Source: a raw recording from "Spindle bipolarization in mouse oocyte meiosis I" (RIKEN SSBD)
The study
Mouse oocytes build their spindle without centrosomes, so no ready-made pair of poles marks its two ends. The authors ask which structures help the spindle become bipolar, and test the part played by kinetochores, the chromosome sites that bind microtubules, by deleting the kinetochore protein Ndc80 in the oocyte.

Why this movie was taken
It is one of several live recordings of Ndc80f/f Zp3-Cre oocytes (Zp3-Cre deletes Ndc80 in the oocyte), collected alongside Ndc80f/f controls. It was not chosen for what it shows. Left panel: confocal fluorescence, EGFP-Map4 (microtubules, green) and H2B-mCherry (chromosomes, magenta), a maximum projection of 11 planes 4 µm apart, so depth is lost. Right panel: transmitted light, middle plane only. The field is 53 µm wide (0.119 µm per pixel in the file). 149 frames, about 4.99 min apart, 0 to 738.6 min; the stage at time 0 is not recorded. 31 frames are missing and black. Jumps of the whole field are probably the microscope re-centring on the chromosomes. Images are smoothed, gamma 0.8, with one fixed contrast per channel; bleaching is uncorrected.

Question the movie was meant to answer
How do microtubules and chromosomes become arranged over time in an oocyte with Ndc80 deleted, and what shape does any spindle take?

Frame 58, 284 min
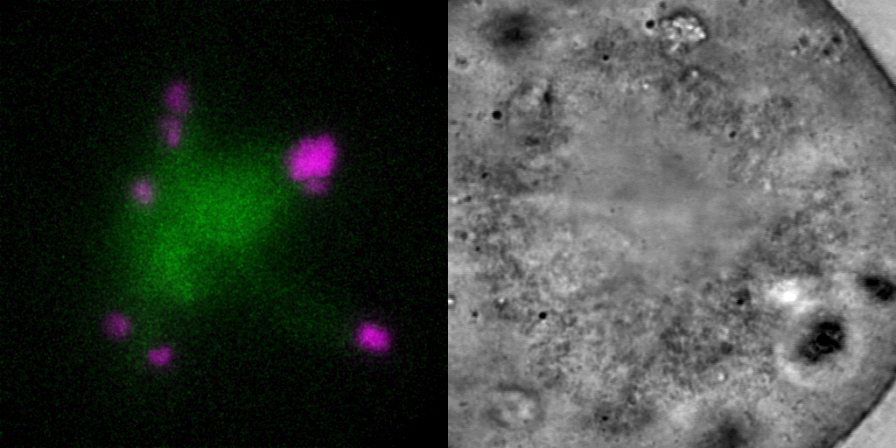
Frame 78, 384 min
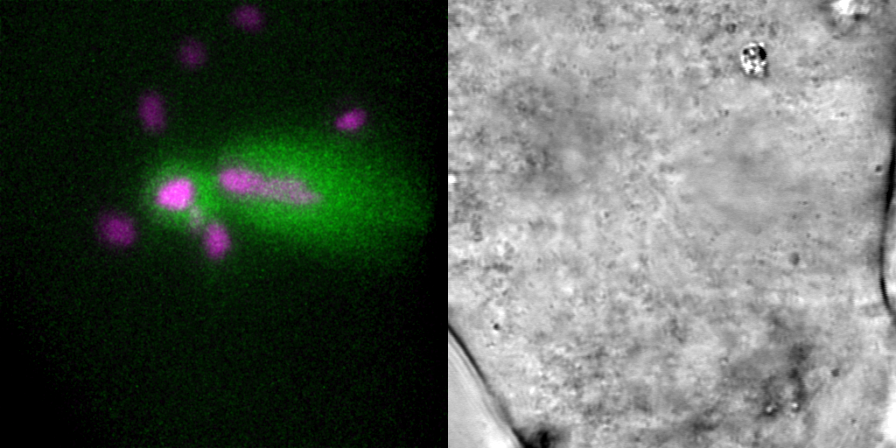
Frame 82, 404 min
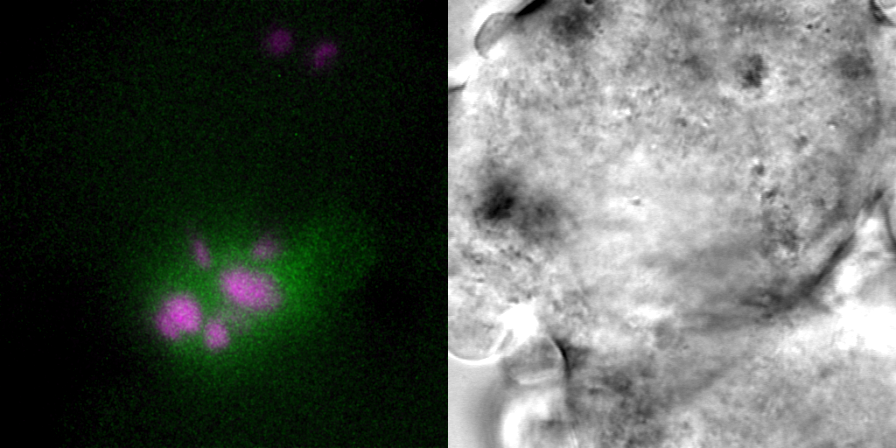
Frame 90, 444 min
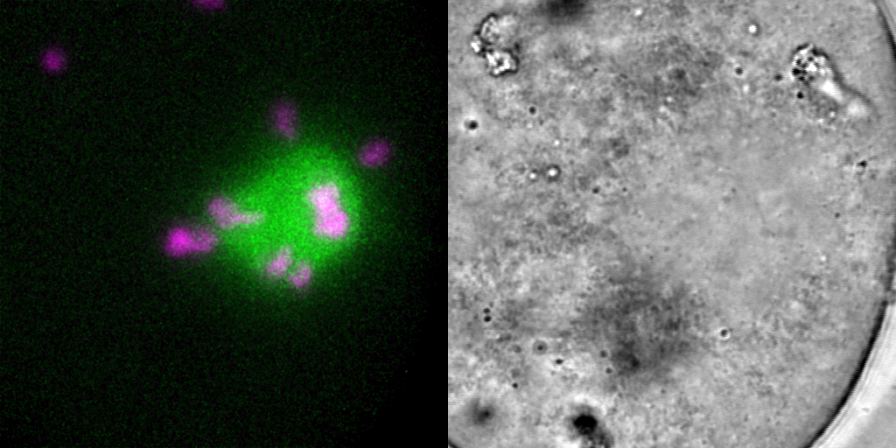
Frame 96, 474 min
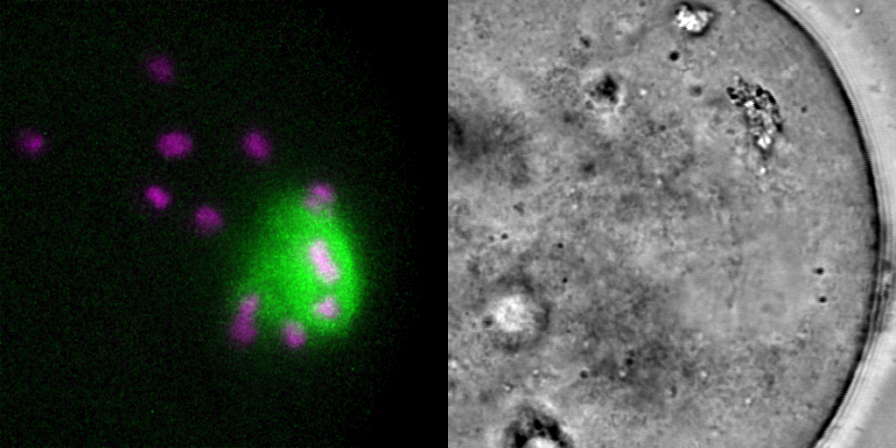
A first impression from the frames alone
The furrow starts where a chromosome-poor microtubule end faces the cortex. Seen: at 384 min the Map4 body points its broad end at the margin, and the chromatin streak and compact clump occupy the other half, with the streak's near end roughly 14 µm from the margin in projection. That margin turns inward first, then a cleft crosses the oocyte at 399-414 min. Established: in normal mouse oocytes, chromatin close to the cortex helps specify the polar-body site. Inference: here microtubules or midzone-type signals, not nearby chromosomes, may have placed the furrow, so Ndc80 loss may uncouple furrow position from chromosome position. Chromosomes outside the imaged depth remain a caveat.

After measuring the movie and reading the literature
Furrow meets microtubules, but chromosomes had just left
In one mouse egg cell lacking a chromosome-attachment protein, the cell surface pinched in near a chromosome-poor end of the microtubule mass, but 20 minutes earlier a large clump of chromosomes lay close to the same side, so the movie does not show that microtubules placed the pinch without chromosomes.

The decisive tests (a cortical marker, 3D positions, cortex registration, more oocytes) are not available here, registration failed, and the single comparable movie goes against the reader's claim. Everything below concerns one furrow in one oocyte.

The geometry the first reader saw is real. At 384-389 min Map4 comes within 1-2 µm, in projection, of the inward-curving margin, while the main chromatin streak ends about 14-15 µm back, a value stable across thresholds. Map4 along the margin peaks at the inward stretch. A cleft then crosses the field. One detached chromosome is nearer, at 9.6 µm, and at frames 78 and 80 the Map4 peak lies about 5 µm from the most inward point.

The interpretation treats that snapshot as the state that chose the furrow site, and the preceding frames undercut this. At 359 and 364 min the largest chromatin clump sat at the tip of a Map4 arm, 1.4-2.4 and 3.4-4.3 µm from this side of the oocyte. It then withdrew to 9.2, 11.9 and 13.9 µm. The end became chromosome-poor because chromatin left. This fits the paper's definition of anaphase in these oocytes: abrupt rearrangement, centripetal chromosome movement, shrinkage of the microtubule mass, then cytokinesis. Whether earlier chromatin primed the cortex is untested.

The order of events is also unproven. The margin was already flattened at 364-374 min, when Map4 there was weak or modest at 369-374 min. Frame 77 is missing, and by frame 78 the opposite margin is only 46 µm away, so both sides may be constricting together.

Other movies: in the control the furrow neck is crossed by a chromatin-free Map4 midzone, though chromatin is nearer, about 4-8 µm. In the other Ndc80-deleted oocyte the cleft at 387 min is 0-4.9 µm from chromatin, 1.7-7.1 µm from a Map4 strand and 13-18 µm from the brightest Map4: 0 of 1 repeats. The rescue shows no division in sampled frames, and the fused pair is too coarse.

The supposed conflict with known biology is weak. In mouse eggs chromatin induces the cap and, separately, the midzone induces the furrow at nearby cortex. Meiosis I oocytes with central chromosomes still furrow, and the midzone is described as directing furrowing.

Projection could create apparent Map4-margin contact; it cannot create a gap to imaged chromatin, but chromosomes outside the stack would be missed. I favour a disordered but ordinary anaphase I furrow (about 70%). Chromosome-independent placement stays possible, at about 10%.

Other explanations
(1) Microtubules alone place the furrow, independently of chromosomes past or present (about 10%). For: Map4 peaks at the inward margin with main chromatin about 14 µm away. Against: chromatin lay near that side 20 min earlier; the margin was already flattened when Map4 there was weak; in L18 chromatin is at the cleft and the brightest Map4 is 13-18 µm off, though a Map4 strand is 2-7 µm away; PMC3179692 states that chromatin-less spindles induce no cap or protrusion (protrusion data unpublished).

(2) Furrow position is unrelated to the microtubule end, set by shape or global contraction (about 15%). For: early flattening; both sides already narrow at frame 78; about 5 µm offset between Map4 peak and most inward point at frames 78 and 80. Against: the Map4 peak matches the inward margin at frame 79. One cell cannot decide.

(3) Projection artefact (about 5%): Map4 and margin could be at different depths, and contact is therefore unproven. A gap to imaged chromatin cannot be created by projection, since projected distance is a lower bound, but chromosomes outside the stack would be missed.

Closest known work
Nearest: PMC3179692 (opened): mouse MII eggs; chromatin induces the cortical cap; separately the anaphase midzone induces a furrow, unilateral then bilateral, dependent on distance to cortex; chromatin-less spindles inactive for cap and protrusion. Same: furrow next to microtubules rather than directly over chromatin. Differs: bipolar MII spindle, actin and myosin stained.
PMC3256179 (opened): MI mouse oocytes with centrally placed chromosomes still furrow; cortical differentiation positive but nonessential. Same: MI furrow without chromatin near cortex. Differs: cAMP drugs, Hoechst, no kinetochore loss.
PMC7341875 (opened): spindle midzone directs furrowing of overlying cortex in MI; slow midzones furrow deep in the oocyte. Differs: Nampt depletion, bipolar spindle.
PMC7571700 (opened): C. elegans klp-18 oocytes extrude polar bodies without spindle bipolarity or segregation. Differs: species, mutant.
PMC6398982 (abstract only): microtubule plus ends activate RhoA in Drosophila cells.
Left as new: only a single example of this geometry in an Ndc80-deleted mouse MI oocyte.

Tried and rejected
Brightfield phase correlation with rotation, to place the frame-74 cortical spot on the frame-79 furrow, was weak and dominated by the margin and is not used. A granule-cluster track agreed only roughly and its second landmark was lost; not used as evidence. The first distance script failed on an indexing bug and was redone, then checked against threshold. Automatic circle fits were unreliable, so no cell size or furrow regression is claimed. My earlier wording that L18's microtubules lay elsewhere was too strong: a Map4 strand is 2-7 µm from that cleft. Searches for Ndc80/Hec1 and furrow placement in mouse oocytes gave no direct match in titles and abstracts.

